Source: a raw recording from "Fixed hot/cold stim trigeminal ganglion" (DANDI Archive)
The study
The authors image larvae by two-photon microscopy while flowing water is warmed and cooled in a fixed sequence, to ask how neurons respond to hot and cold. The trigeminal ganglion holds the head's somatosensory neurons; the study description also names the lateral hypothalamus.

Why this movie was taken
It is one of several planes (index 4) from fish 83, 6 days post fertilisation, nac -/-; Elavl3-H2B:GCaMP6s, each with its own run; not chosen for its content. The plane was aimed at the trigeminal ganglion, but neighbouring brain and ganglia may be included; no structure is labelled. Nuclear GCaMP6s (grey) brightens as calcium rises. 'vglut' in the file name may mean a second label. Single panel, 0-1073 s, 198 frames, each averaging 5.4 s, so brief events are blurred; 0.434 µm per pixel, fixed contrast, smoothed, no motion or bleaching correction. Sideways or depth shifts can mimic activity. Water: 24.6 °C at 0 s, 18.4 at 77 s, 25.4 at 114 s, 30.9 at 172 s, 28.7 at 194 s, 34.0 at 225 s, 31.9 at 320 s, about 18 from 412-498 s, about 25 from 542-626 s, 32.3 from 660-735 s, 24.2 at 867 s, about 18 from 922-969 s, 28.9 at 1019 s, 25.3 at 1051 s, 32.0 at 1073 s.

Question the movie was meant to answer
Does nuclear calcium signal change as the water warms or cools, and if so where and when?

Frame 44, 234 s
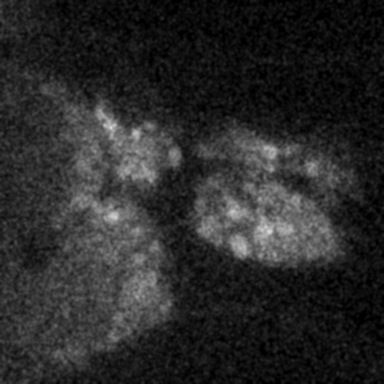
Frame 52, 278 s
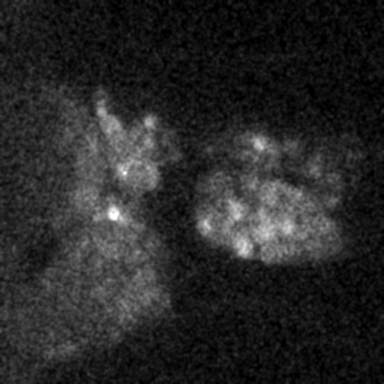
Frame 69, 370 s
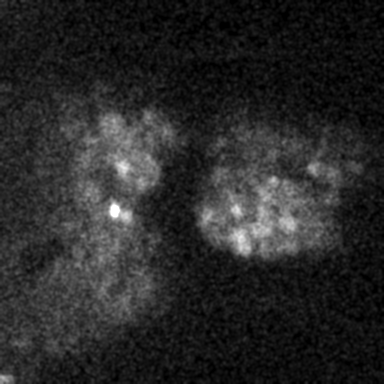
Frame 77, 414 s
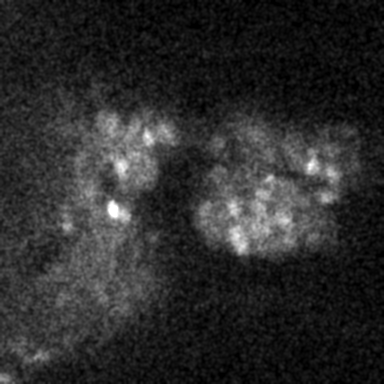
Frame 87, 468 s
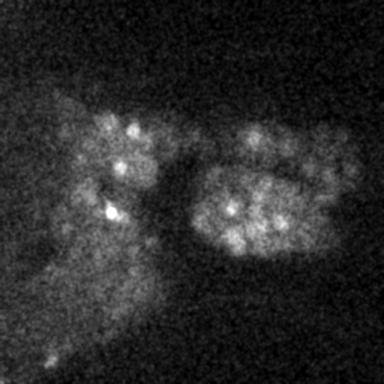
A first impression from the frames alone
The same sparse ganglion neurons burst together, irregularly, only in water of about 30 °C or more. Seen: largely the same nuclei rise to about 1.3-2.2 times their surrounding level at 223, 283, 724 and 763 s, mostly for one frame, while most of the ganglion stays patchy and the neighbouring mass does not step up. Two events fall in steady hot or already cooling water, and no burst follows at 30.9 °C, at 28.9 °C or by 32.0 °C at the end. Known: some trigeminal neurons sense heat, and TRPV1 contributes in larval zebrafish. Inference: heat raises the chance of a burst rather than setting a graded rate. Shared skin territory, coupling between cells, or touch input from heat-evoked struggling could synchronise them.

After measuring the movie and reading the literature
Zebrafish head sensory neurons brighten together in heat
In one young zebrafish, a few cells in what is probably the head's touch-and-temperature ganglion brightened together four times in one recording, each time in hot water, but a different group in the same ganglion also did so once in cool water, and struggling or touch could not be ruled out as the trigger.

What could not be tested comes first. There are no unaveraged frames, tail records, paralysis, flow-only control or cell marker, so heat as the cause, trigeminal identity and the reason for synchrony are inferences. One claim failed: ganglion cells are not active together only at 30 °C or more. In plane 0, 3 of 10 bursts began in cooler water, one at 20.9 °C.

What is seen is sound. In the main plane a handful of nuclei brighten together at 223, 283, 724 and 763 s. A leave-one-out template ranked exactly these four frames first of 198. Nuclei rose by up to 164%, the rest of the ganglion by 5-12%, the brain not at all. At each event 3 to 5 of five nuclei took part. Within hot water alone, independent firing would give 0.26 joint frames; 5 were seen, from four events. The nuclei were chosen from those events, so that test flatters the result.

Movement is the obvious artefact. None of five burst onsets lies near the eight motion-like frames. The 223 s event does overlap a drift, and the surrounding texture is altered there; the other three are clean. Averaging 13 raw frames could hide twitches and merge cells firing seconds apart, so 'together' means within 5.4 s. It should not make the same separate nuclei recur.

Is it heat? In this movie all four events fall in the hottest quarter of the time, which is weak alone (p = 0.045). In plane 5, four of four events are above 32 °C (p = 0.071), but only one clearly involves the group; the others are mainly one nucleus. A different cluster bursts in plane 1 (7 of 7 in hot water) and plane 0 (7 of 10). There peaks generally shrink in sustained heat, so adaptation to heating competes with the first reader's threshold on burst probability. Two other fish, with unmatched planes, showed no clear recurring group. The finding therefore rests on one fish.

Struggling that feeds back through touch remains the chief rival. In plane 0, 6 of 10 bursts lie near motion-like frames against an 11% base rate; in the main plane none of 5 do.

The record has no paper. The nearest work opened, PMC10423815, reports strong spontaneous trigeminal calcium peaks in paralysed larvae, without temperature; PMC12633415 reports larval trigeminal responses to stronger heat. What is left is the recurrence of largely the same few nuclei together in hot water: a modest new case of known activity.

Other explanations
1. Sideways or depth movement: unlikely for z4 (about 0.07). Brain correlation z is -0.6, -1.5, -0.2 and 0.4 at the four frames, and 0 of 5 burst onsets lie near the 8 motion-like frames, including the largest at frame 99. Against: 98th-percentile brain step at frame 42, and altered remaining ganglion texture at 41-42 (z about -3.5, among the worst frames). So the 223 s event is less secure; the other three are clean (z -1.3 to -1.9).
2. Averaging or display: each frame is the mean of 13 raw frames. Averaging could hide a brief twitch and make cells firing seconds apart look simultaneous, so synchrony is only known to 5.4 s. It would not by itself make the same separate nuclei recur; a one-raw-frame flash would have to be about 13 times brighter to double a nucleus (inference). Contrast is fixed within the movie; clipping affects 0.03% of pixels and could only blunt peaks. One optical plane, so no projection.
3. Touch or self-motion input from heat-evoked struggling: open (about 0.35). For: plane 0, 6 of 10 onsets near motion-like frames (base 11%), including the cool one; plane 1, 2 of 7 (base 14%). Against: z4 0 of 5, plane 5 0 of 1, and many cool motion-like frames without bursts. The measure can be moved by brain activity and misses brief twitches.
4. Spontaneous activity unrelated to heat: about 0.1. Strong spontaneous peaks occur in paralysed larvae (PMC10423815); clustering in heat argues against, the modest single-movie p does not exclude it.
5. Flow or pump disturbance: about 0.05-0.1, not testable; 283 and 724 s fall at nearly steady temperature.
6. Coupling within the ganglion: not testable; bursts lacking a member mean it would not be obligatory.

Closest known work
Nearest opened: PMC10423815 (passages). Two-photon GCaMP6s in trigeminal afferents of paralysed 4-day zebrafish; strong spontaneous calcium peaks in most recordings, source unknown. Same: large irregular trigeminal transients in larvae. Differs: no temperature series; no synchronous heat-linked group in the passages read. What is left as new is only the recurrence of largely the same few nuclei together in hot water, in one fish.
PMC12633415 (passages): trpa1b+ trigeminal neurons of larval zebrafish respond to AITC and to heat above 37 °C; 31.5 °C is mildly aversive to larvae. Differs: hotter stimulus, no repeated joint bursts in the passages read.
PMC9522796 (passages): neonatal mouse trigeminal spontaneous activity, mostly unsynchronised, a few nearby pairs correlated. Differs: ex vivo, constant 25 °C.
PMC5653240 (passages): fly nociceptors answer strong heat with bursts and pauses. Differs: single cells, laser heat.
From memory, not checked: Haesemeyer and colleagues on heat-responsive trigeminal neurons in larval zebrafish; Gau et al. 2013 on TRPV1. One guessed id opened an unrelated paper.

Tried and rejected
Ring-ratio traces: no joint events found, although they are plain by eye, because rings contain other bright nuclei; replaced by background-subtracted traces. Sharpness as a motion measure: mixed signs, uninformative. Rejected: ganglion-wide brightening, frame-wide jump for three of four events, independently heat-driven cells coinciding (with the selection caveat), and a 30 °C rule for the whole ganglion. Searches on ganglion coupling gave no direct match.

